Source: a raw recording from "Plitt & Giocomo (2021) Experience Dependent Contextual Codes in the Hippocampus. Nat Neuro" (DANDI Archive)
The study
Head-fixed mice ran virtual-reality linear tracks whose appearance could be blended between two extremes (morph 0 and 1) while hippocampal CA1 was imaged by two-photon microscopy through an implanted cannula. 'Rare morph' mice trained largely on the extremes; 'frequent morph' mice saw all blends equally often. It asks how prior experience shapes CA1 representation of position and context.

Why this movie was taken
It is one of many recordings collected to relate CA1 activity to track position and context; this excerpt was not chosen for its content. Awake male wild-type mouse R6, rare morph group; CA1 pyramidal cell layer; neurons express jGCaMP7f (AAV1-syn), brighter as calcium rises when a neuron fires. No aligned behaviour record exists, so running, position, track and reward times are unknown. Left: fluorescence. Right: same field, rise above each pixel's median in this clip divided by local noise; active cells are bright spots, fine speckle is noise. 140 frames, 0 to 44.95 s, about 0.32 s apart; each averages 5 raw frames (15.46 frames/s), with 2x2 binning, rigid alignment and 1-2-1 temporal smoothing, so brief events are blurred. Bleaching uncorrected; contrast fixed; scale not recorded; orientation may be rotated or mirrored.

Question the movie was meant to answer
Which cells in the field change in fluorescence, when and where, and is any activity isolated or shared between cells?

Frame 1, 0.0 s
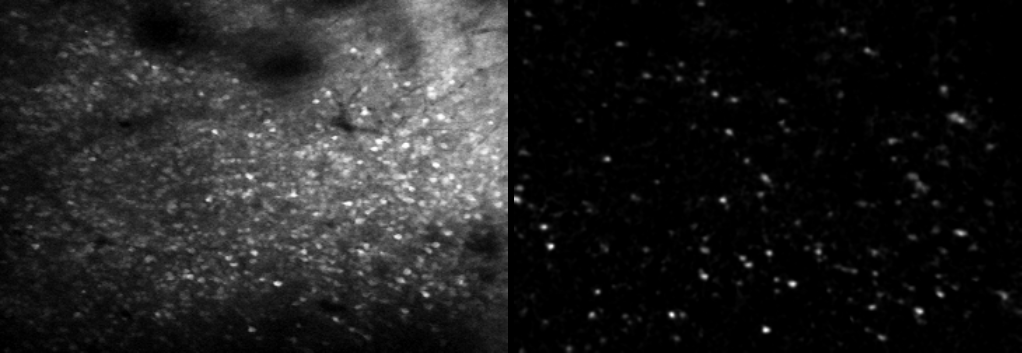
This is the CA1 pyramidal layer of an awake mouse, a sheet of tightly packed excitatory neurons that combine input from CA3 and entorhinal cortex while local interneurons hold most of them quiet. In other work, many of these neurons are place cells, firing in particular parts of an environment and often changing their firing when its appearance changes; the study asks how prior experience shapes that code. When a cell spikes, calcium enters and jGCaMP7f brightens within a fraction of a second, then fades more slowly, so each bright soma reports recent firing rather than single spikes.

At the start, activity is sparse and distributed: dozens of soma-sized spots stand above their own medians, while most of the labelled cells do not. Strongly active cells lie among quiet neighbours across the layer, with several of the strongest toward its lower, dimmer margin. In the close-up, a few faint spots touch, perhaps neighbouring cells active together, and a short thin streak is probably a dendrite carrying calcium. The dark patches and branching gap are probably blood vessels or their shadows. Steady brightness on the left partly reflects expression and focal depth, so it does not by itself mark firing. Without behaviour data, no cell can be assigned a place or context.

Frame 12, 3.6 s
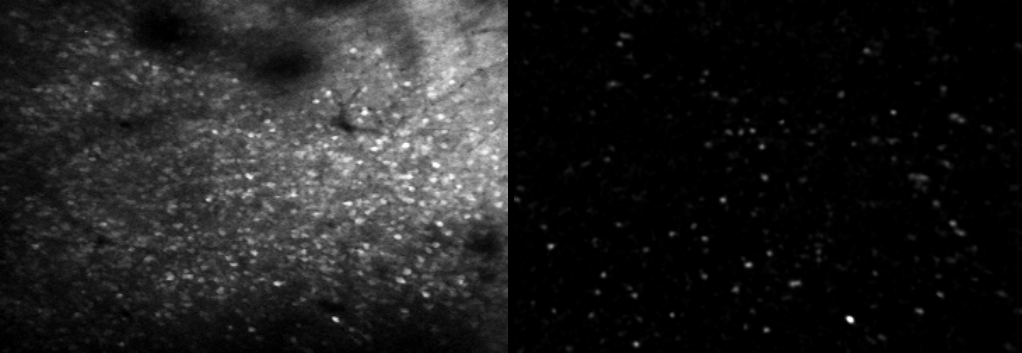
The active set is turning over: most cells that were active at the start fall back toward their medians over about 3 s, while one neuron near the layer's dim lower margin climbs from barely detectable at 0.6 s to the brightest in the field by 3.6 s. jGCaMP7f normally rises within a fraction of a second, so this climb probably reflects repeated spikes or bursts adding calcium faster than the cell clears it. Its near neighbours do not rise with it, so this strong event is isolated.

The fading is shared but gradual and uneven, rather than an abrupt network shutdown. It lasts far longer than the sensor alone needs; in boutons in brain slices jGCaMP7f halves in about 0.1 s after a short spike train (PMC12045362). Firing probably tapers off over seconds, although clearance may be slow in strongly labelled somata. The short dendrite-like streak is nearly gone by 1.9 s. Meanwhile a few nearby cells in mid-layer become weakly active from about 1.9 s and are already fading by 3.6 s, a small overlap in time that need not mean they are connected. A place-field crossing could drive the strong cell's ramp, but this cannot be tested here.

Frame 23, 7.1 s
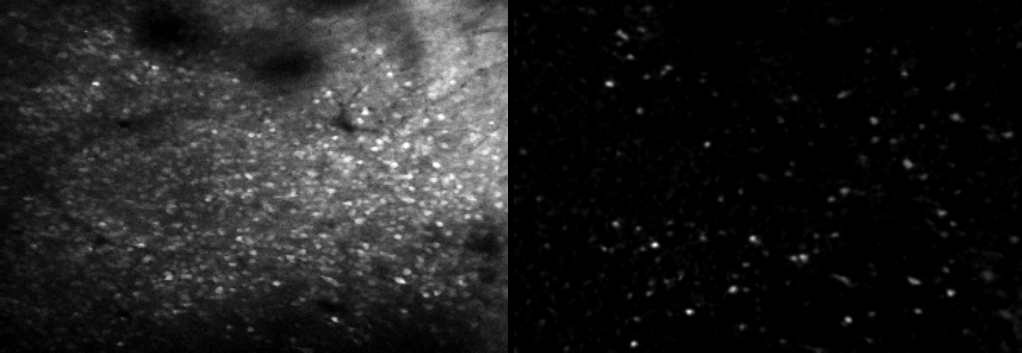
Activity passes to new small groups of neurons while the earlier ones decay. The strong cell near the dim lower margin fades steadily from 3.6 s, so slowly that its firing has probably tapered rather than simply stopped. Two well-separated cells, one mid-layer and one lower, are already rising together at 3.6 to 3.9 s, peak near 5.2 s and are fading by 7.1 s. A dimmer cell beside the lower one follows a similar course. This activity is therefore shared in time, but mostly not between touching cells, and common input is as plausible as chance. A loose cluster in the upper layer also brightens by about 5 s and partly persists.

Recruitment then quickens: between 6.5 and 7.1 s about sixteen well-separated neurons, most of them in the lower half of the layer, rise together, two of the lower ones becoming especially strong by 7.1 s. Such turnover, first staggered and then clustered, would fit successive place fields or an internally generated sequence, but neither can be tested here. Several weaker spots at 7.1 s are elongated amid extra speckle, so slight tissue motion may explain some of them.

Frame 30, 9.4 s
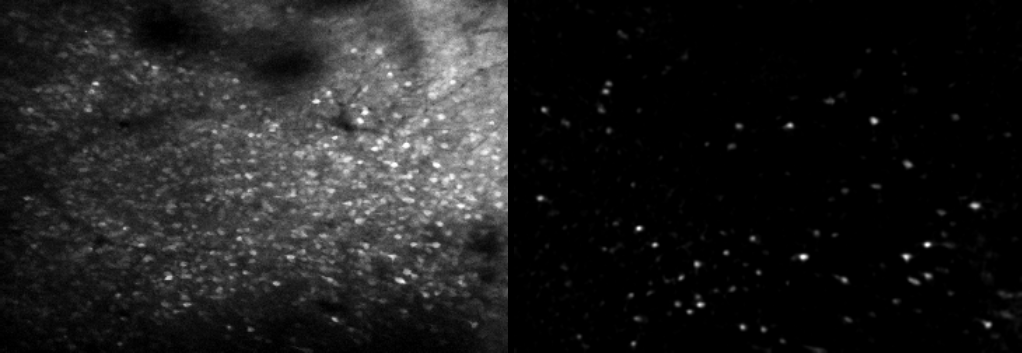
A broader group of CA1 neurons is now recruited almost together. Between 7.8 and 8.4 s, cells scattered across the layer brighten, including a loose lower-layer group, a small upper group and two close but separate cells opposite the lower group. Most reach their height near 8.7 s, then weaker ones fade while the strongest stay bright at 9.4 s. Shared excitation or a brief easing of inhibition could recruit them, as could a sharp-wave ripple, but the smoothed frames cannot resolve ripple timing.

Recruitment is not fully synchronous: one cell of the close pair is faintly active by 7.8 s, ahead of its partner, a third cell nearby keeps climbing to 9.4 s, and a fourth appears only at about 9.1 s. The cells strong at 7.1 s mostly decay meanwhile.

Motion now seems less likely for two elongated spots noted earlier: both hold their place throughout, and one gains a brighter body, probably a soma with a process.

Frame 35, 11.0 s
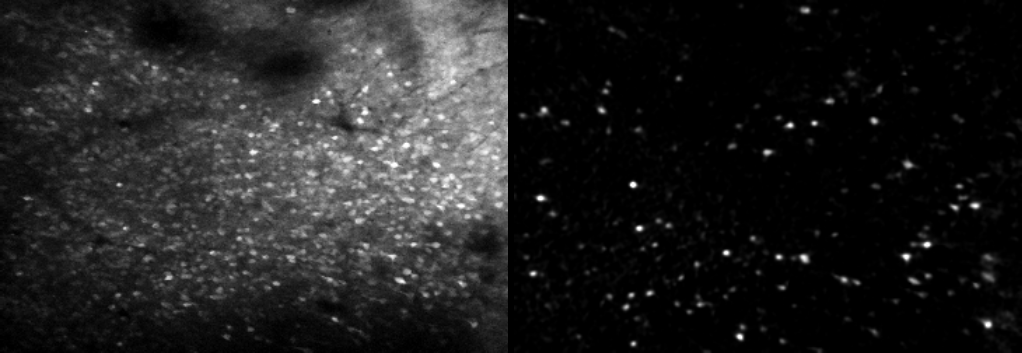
CA1 now recruits its broadest group so far, and much of it nearly together: about forty well-separated neurons brighten between 9.4 and 11.0 s, most of them from 10.3 s, while almost none fade as much. Shared excitation, eased inhibition or many place fields starting at one spot would each produce such a wave.

Onsets still spread over about a second. A previously quiet mid-layer cell is faint at 9.7 s and climbs to among the brightest by 11.0 s, and a second, well separated from it in the upper mid-layer, follows a similar course. A third begins near 10.3 s, and a cell at the lower margin goes from nothing at 10.3 s to very bright at 11.0 s. The slower rises fit repeated spiking better than one burst.

The earlier wave persists beneath the new one. Several of its lower-layer cells fade, but the close pair near the layer's opposite side remains bright, longer than a single brief discharge would readily explain, so firing probably continues there. Near another persistent cell, a small neighbour emerges from 10.3 s, a local overlap that does not show coupling.

Some faint patches and streaks at 11.0 s may be dendrites, neuropil or slight tissue motion, but nearly all the stronger risers are compact spots that also brighten in raw fluorescence, so the wave itself is neuronal.

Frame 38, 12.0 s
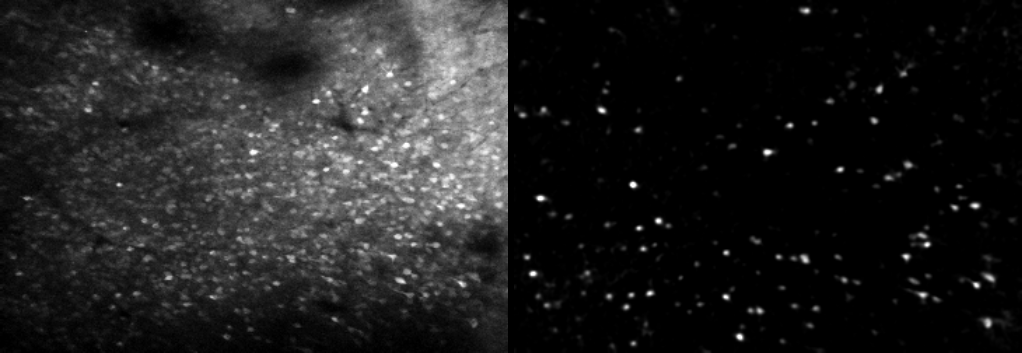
CA1 is still adding active cells while most of the strong ones from the last second stay bright, so the waves overlap. About thirty more neurons across the field brighten between 11.0 and 12.0 s. One in mid-layer, barely detectable at 11.0 s, appears at 11.3 s and is bright by 11.6 to 12.0 s. Its closest neighbours do not rise with it, so it is isolated in space but not in time. This fast step suggests a burst, perhaps followed by a little continued firing. Several small lower-layer cells also emerge by 11.6 s, including two neighbours that rise together.

Another lower-layer neuron brightens along with a thin process leading from its soma, which probably is a dendrite: back-propagating spikes are known to carry calcium into dendrites. The close pair dims only slightly, while a neighbour above it climbs, so local activity overlaps without showing coupling.

The fine speckle and many faint patches of 11.0 s subside as compact somata persist, which separates the recruited cells from motion, focus or noise.

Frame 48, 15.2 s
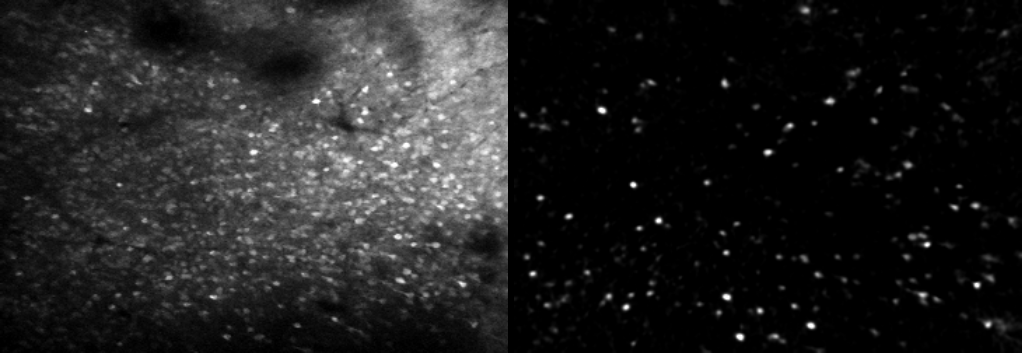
CA1 replaces the cells of the earlier wave almost one for one, so the active set changes while its size holds. Many somata strong at 12.0 s dim over the full 3 s, slowly enough that some firing probably continues, and a similar number of neurons join or fire again.

One cell that was weak at 12.0 s is bright by 12.9 s and stays bright. Then, between 13.3 and 14.2 s, nearly thirty scattered neurons brighten together with hardly any fading, another shared episode. Within a small lower-layer cluster, one neuron dims until 13.3 s and rebrightens by 14.2 s, as does a weak neighbour, while others close by keep fading. Its renewed spiking is thus selective within the cluster but falls in step with the wider field. Another lower-layer cell strengthens with a thin process, probably a dendrite, that is barely visible by 15.2 s although the soma stays bright.

Two lower-layer cells start nearly together around 14.2 s, but one peaks near 14.6 s and fades as the other keeps climbing. Their onsets could share input; their differing courses suggest separate spike trains. From about 14.9 s a further exchange begins, several neurons dropping as others rise, and a well-separated upper-layer cell stands out by 15.2 s.

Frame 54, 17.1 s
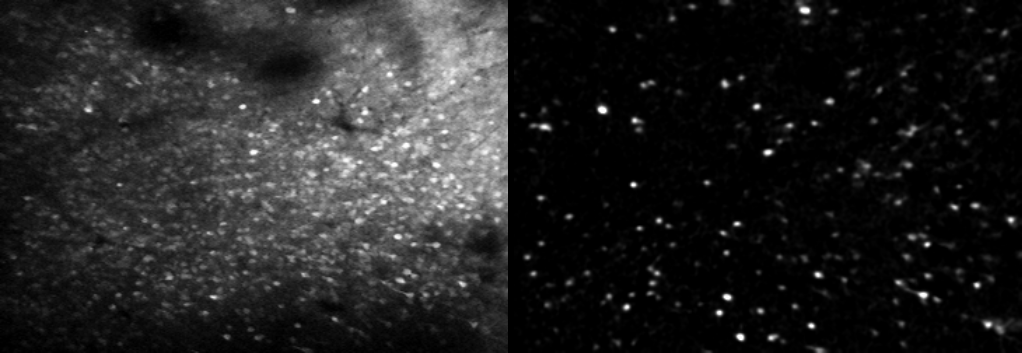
CA1 steps up to its largest active set so far: between 15.2 and 15.8 s about thirty well-separated neurons, from the upper layer to the lower margin, brighten together while almost none fall. They are compact and hold their places, so this is shared recruitment rather than a shift of the tissue. A common excitatory input, eased inhibition or many fields beginning at one place or event could produce it; the smoothed frames cannot tell these apart.

Within this step, the lower-layer neuron with the process fires again: its soma and thin process brighten together by 15.8 s and hold to 17.1 s. This joint return strengthens the reading that the process is its dendrite, filled with calcium by back-propagating spikes. Because many cells rise at the same moment, the burst is not specific to this neuron. The brighter spot at the process's far end rises with them, dips by 16.5 s while the soma stays bright, then climbs again by 17.1 s, a first hint that it is another cell.

The upper-layer cell that emerged at 15.2 s is strong by 15.8 s, and a distant upper mid-layer cell and small lower-layer cells join at the same time. A few neurons climb more gradually to 17.1 s, while several others decay smoothly.

The faint speckle and streaks of 17.1 s are different: they come with a slight loss of sharpness and probably reflect motion or focus change.

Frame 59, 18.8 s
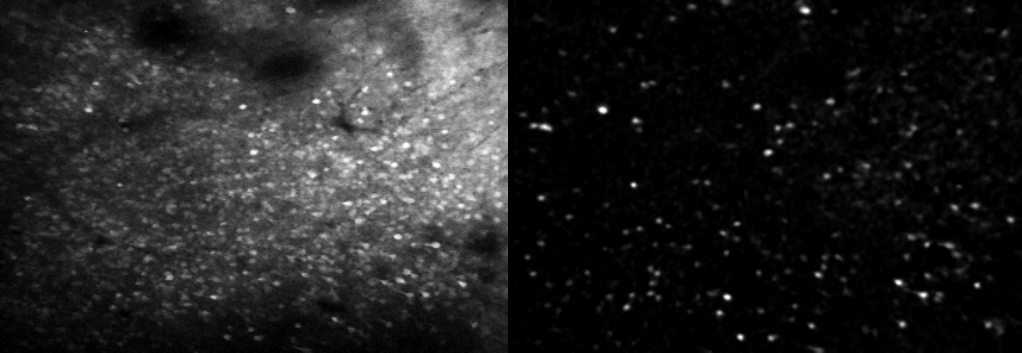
CA1 is now mostly decaying: few neurons join, and most of the active somata dim steadily over 1.7 s, as expected when firing slows and calcium is cleared. The pace varies. A close upper-layer pair is nearly gone by 18.8 s, whereas another upper-layer cell and a few strong lower-layer cells remain well above their medians, through slower decay or continued firing.

The clearest exception is the bright spot at the far end of the lower-layer neuron's process. It climbs from 17.1 s to rival the soma by about 18.1 s and holds, while soma and process fade. Back-propagating spikes from that soma would not readily explain opposite courses, so the spot is probably a separate neuron firing on its own, although a local dendritic calcium event remains possible.

Nearby, an elongated structure brightens gradually as the compact cell beside it dims. It could be a soma with a process, and their opposite courses again suggest independent activity in close neighbours.

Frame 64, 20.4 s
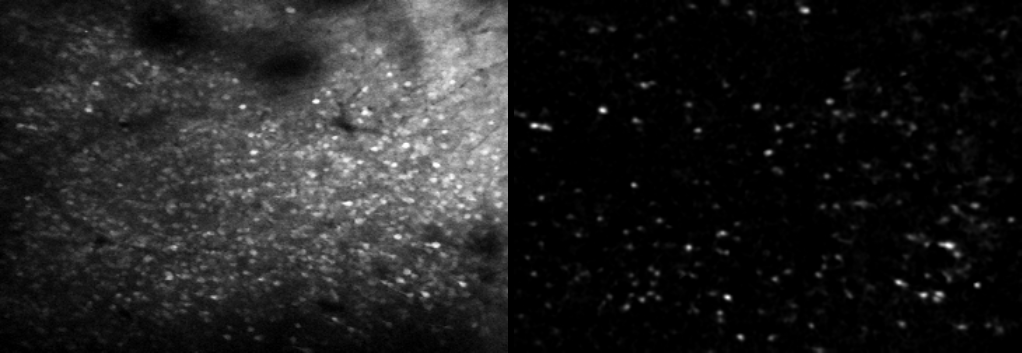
CA1 is still mostly letting calcium fall, but a few neurons in the lower layer, some of them close neighbours, begin or strengthen their own firing. The elongated structure noted at 18.8 s keeps climbing to about 20.0 s, then holds. Its compact body and short tapering process brighten together while the small cell beside it stays dim, supporting a soma with a proximal dendrite. The rise lasts more than a second, so repeated spiking is more likely than a single burst.

Nearby, the cell with the long process and the bright spot at its far end now both decline, the connecting process fading from view by about 19.7 s. Meanwhile two touching spots on the other side of that cell's soma, away from its process, strengthen together while the soma dims, either neighbouring cells sharing input or parts of one further cell.

Elsewhere, a lower-layer neuron emerges by 20.0 s and is clear at 20.4 s, apparently alone. A diffuse, elongated mid-layer patch also builds from about 19.7 s, perhaps dendrite or neuropil, though a small tissue shift could contribute.

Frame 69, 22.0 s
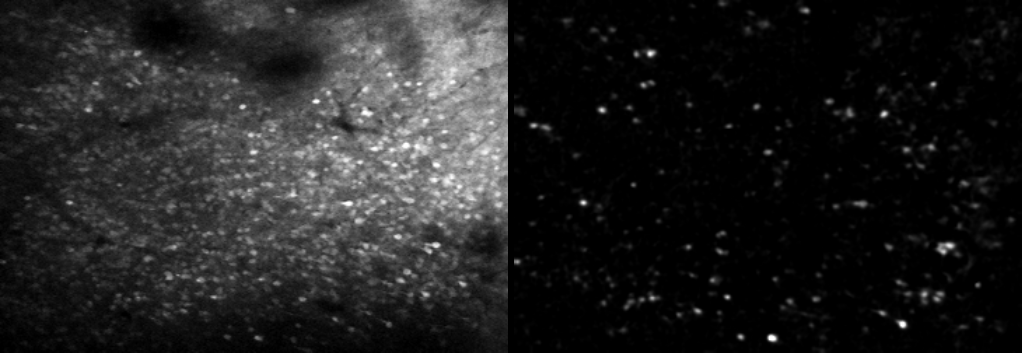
CA1 swings sharply back toward recruitment: about two dozen well-separated neurons brighten between 21.0 and 22.0 s while the previous set decays. An upper-layer cell is faint at 21.0 s and bright at 22.0 s, and a cell at the dim lower margin, still dimly lit from earlier firing, fires again over the same second. Another lower-margin cell brightens strongly at 21.7 s, followed by a thin process, probably a dendrite carrying calcium from the same firing. A mid-layer cell far from these is also clear at 21.7 s. So many clustered onsets would fit shared drive, easing of inhibition or a common place or event better than chance alone, though they are not exactly synchronous.

Recruitment also occurs next to already active cells. Small spots beside the elongated lower-layer soma emerge from 21.3 s and strengthen as its own body dims slightly, so they are probably one or more neighbours, although proximal dendrite cannot be excluded. Nearby, the long-process cell keeps fading.

The elongated mid-layer patch holds its place and gains a compact core, making a soma with a process more likely than tissue shift.

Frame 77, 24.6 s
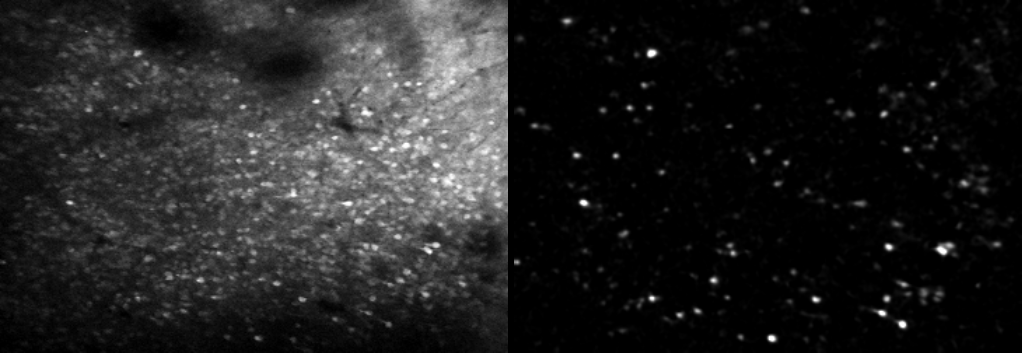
CA1 keeps recruiting scattered neurons, and several that were weak at 22.0 s now reach a sustained high level. Beside the bright lower-layer cluster, one cell climbs by 23.0 s and stays bright. A lower-layer neuron closer to the margin follows nearly the same course, and two separate upper mid-layer cells also stand out by 23.0 s. Their overlapping rises could reflect shared excitation or chance. The plateaus suggest repeated spiking, though slow calcium clearance also prolongs them.

Within the cluster, a small spot beside the elongated soma strengthens and outshines the rest while the older body dims slightly. This favours a separately firing neighbour over dendrite.

The lower-margin cell stays bright as a compact spot along its process strengthens by about 23.0 s. This could be calcium in its dendrite or another soma lying in line.

A second, smaller step follows: a lower-layer neuron is faint at 23.6 s and clear by 24.3 s, and several others far from it, in lower, mid- and upper layer, start at nearly the same moment. The group beside that lower-layer cell barely changes, so the shared timing does not follow proximity. In the upper layer, one member of a close pair strengthens as its partner fades, so even near neighbours follow different activity.

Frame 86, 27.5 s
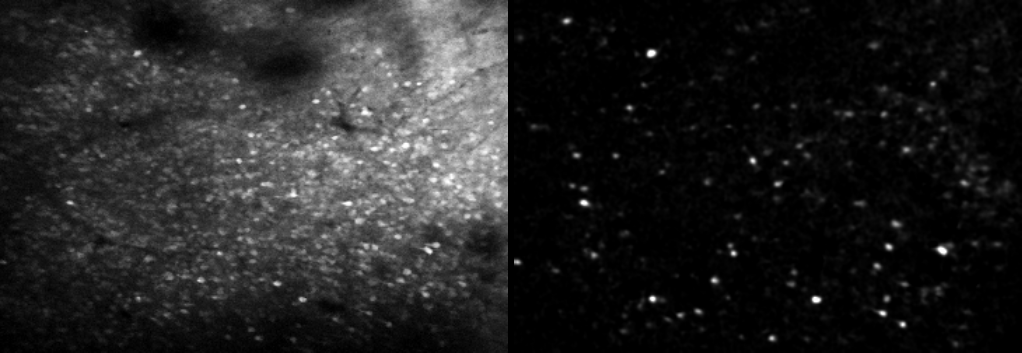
CA1 is mostly clearing calcium from the last wave after one more short rise. In the lower layer, two neurons on either side of an already active cell rise nearly together by 25.2 s, peak around 25.9 s, then fade, while the cell between them only dims slowly. Several well-separated cells in the upper, mid- and lower layer crest in the same half second and fall with them. This matched timing across the field favours shared input over a purely local effect, and the activity does not simply spread through touching cells. Rise and fall each take a second or more, so these were probably short trains of spikes rather than single discharges.

In the neighbouring cluster, the dominant cell stays bright as the spots beside it fade, further support for separate neurons. Near the lower margin, the soma and the spot along its process decline together, which leaves dendrite or second soma unresolved.

Two separate cells run against the decline: a lower-layer neuron strengthens to about 26.5 s and holds, and a mid-layer one stands out by 26.5 s, suggesting continued or renewed spiking. The fine speckle and mesh at 27.2 to 27.5 s more likely reflect motion or focus change than recruitment.

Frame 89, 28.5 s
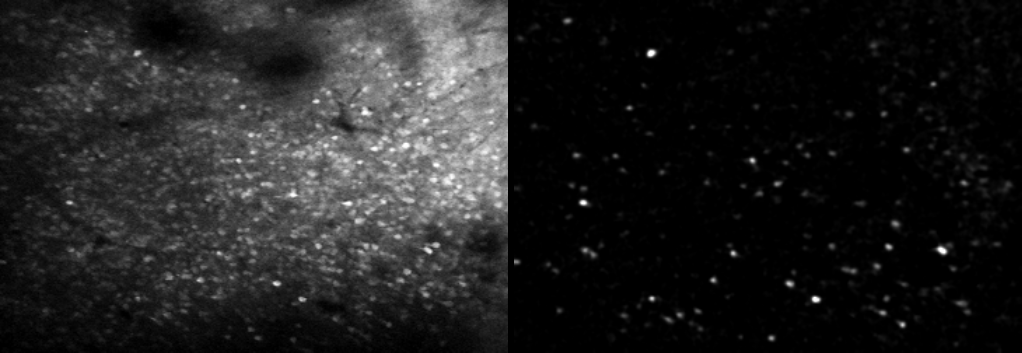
CA1 shifts toward weak, scattered recruitment while most cells from the last wave slowly lose calcium. In the lower layer, a neuron near a persistently bright cell climbs steadily from barely detectable at 27.5 s to clearly active by 28.5 s, while that brighter cell changes little. This second-long rise suggests repeated spikes confined to one of the two. Nearby, two touching spots emerge at 28.1 s and strengthen together, as do a small cell just above them and another well separated in mid-layer. Their similar onsets could reflect modest shared excitation or chance; the touching spots may be two neighbours or one soma with its process.

The dominant cell of the lower-layer cluster stays bright while several others fade, so continued firing there is likely, although slow calcium clearance may contribute. The mesh of 27.5 s largely subsides as compact somata persist, supporting motion or focus change rather than broad neuronal activity. These new somata hold their positions as it clears, making recruitment more credible.

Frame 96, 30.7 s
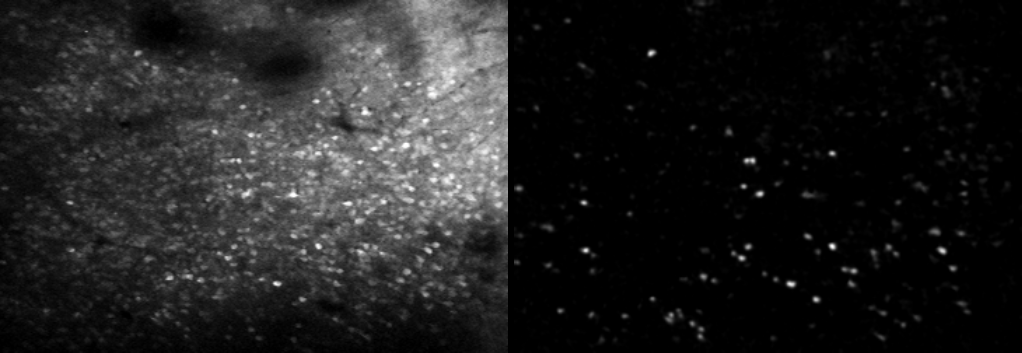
CA1 turns recruitment up again: the weak activity of 28.5 s grows into a broader scattered wave as the previous strong cells lose calcium. In the lower layer, one neuron climbs from faint at 28.5 s to bright by about 29.1 to 29.8 s and holds. A mid-layer cell well away from it follows almost the same course, as does a distant lower-layer cell near the opposite side. These matched onsets suggest shared excitation or eased inhibition, and the plateaus fit repeated spiking.

The wave is not a random draw. About half of the roughly thirty-five neurons that rise here were also active in the first 2 s of the clip, over three times the number expected by chance, although many of them were quiet in between. A return to the same place or trial phase would bring the same cells back, but without behaviour this stays a guess.

Two touching lower-layer spots and a third just below strengthen together by 29.1 s, then dim together, so local overlap is real here, whether from neighbours or parts of one cell. Nearby, the long-bright cell fades while the neighbour that began climbing earlier stays bright, supporting separate firing.

Recruitment continues in mid-layer, where a second spot joins an active cell by about 30.1 s and another cell below strengthens. A thin beaded streak emerging in the lower layer by 30.1 s may be dendrite, but slight motion could contribute.

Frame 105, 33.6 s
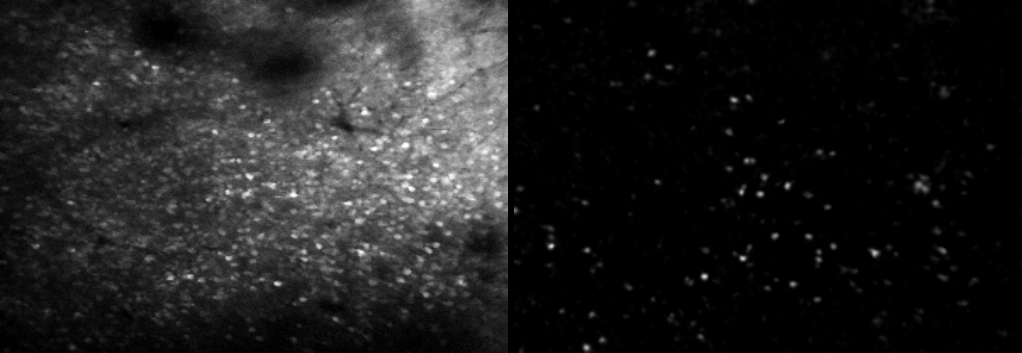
CA1 hands activity from the last wave to a smaller, staggered set of neurons. Most lower-layer cells strong at 30.7 s dim smoothly over 3 s; the touching spots and the third below them keep falling together.

Against this decline, a faint elongated structure in the lower layer becomes a bright, irregular soma by 31.7 s, peaks near 32.0 s and then fades slightly. Its short extensions are probably proximal dendrites, and its neighbours do not rise with it, so its firing is largely cell-specific. Another lower-layer neuron already weakly active strengthens to about 32.0 s and holds for roughly a second.

Around 32.3 s, separate lower- and mid-layer cells emerge, as does one at the lower margin, and an upper mid-layer pair strengthens through 33.6 s. A diffuse mid-layer patch also builds steadily; it may be several adjoining cells or neuropil, with a focus change still possible.

The set as a whole keeps returning to the clip's opening: 13 of the 25 or so rising cells, the irregular soma among them, were active in the first 2 s, where fewer than 4 would be expected. Repetition of one ordered activity pattern now explains the overlap better than unrelated bursts.

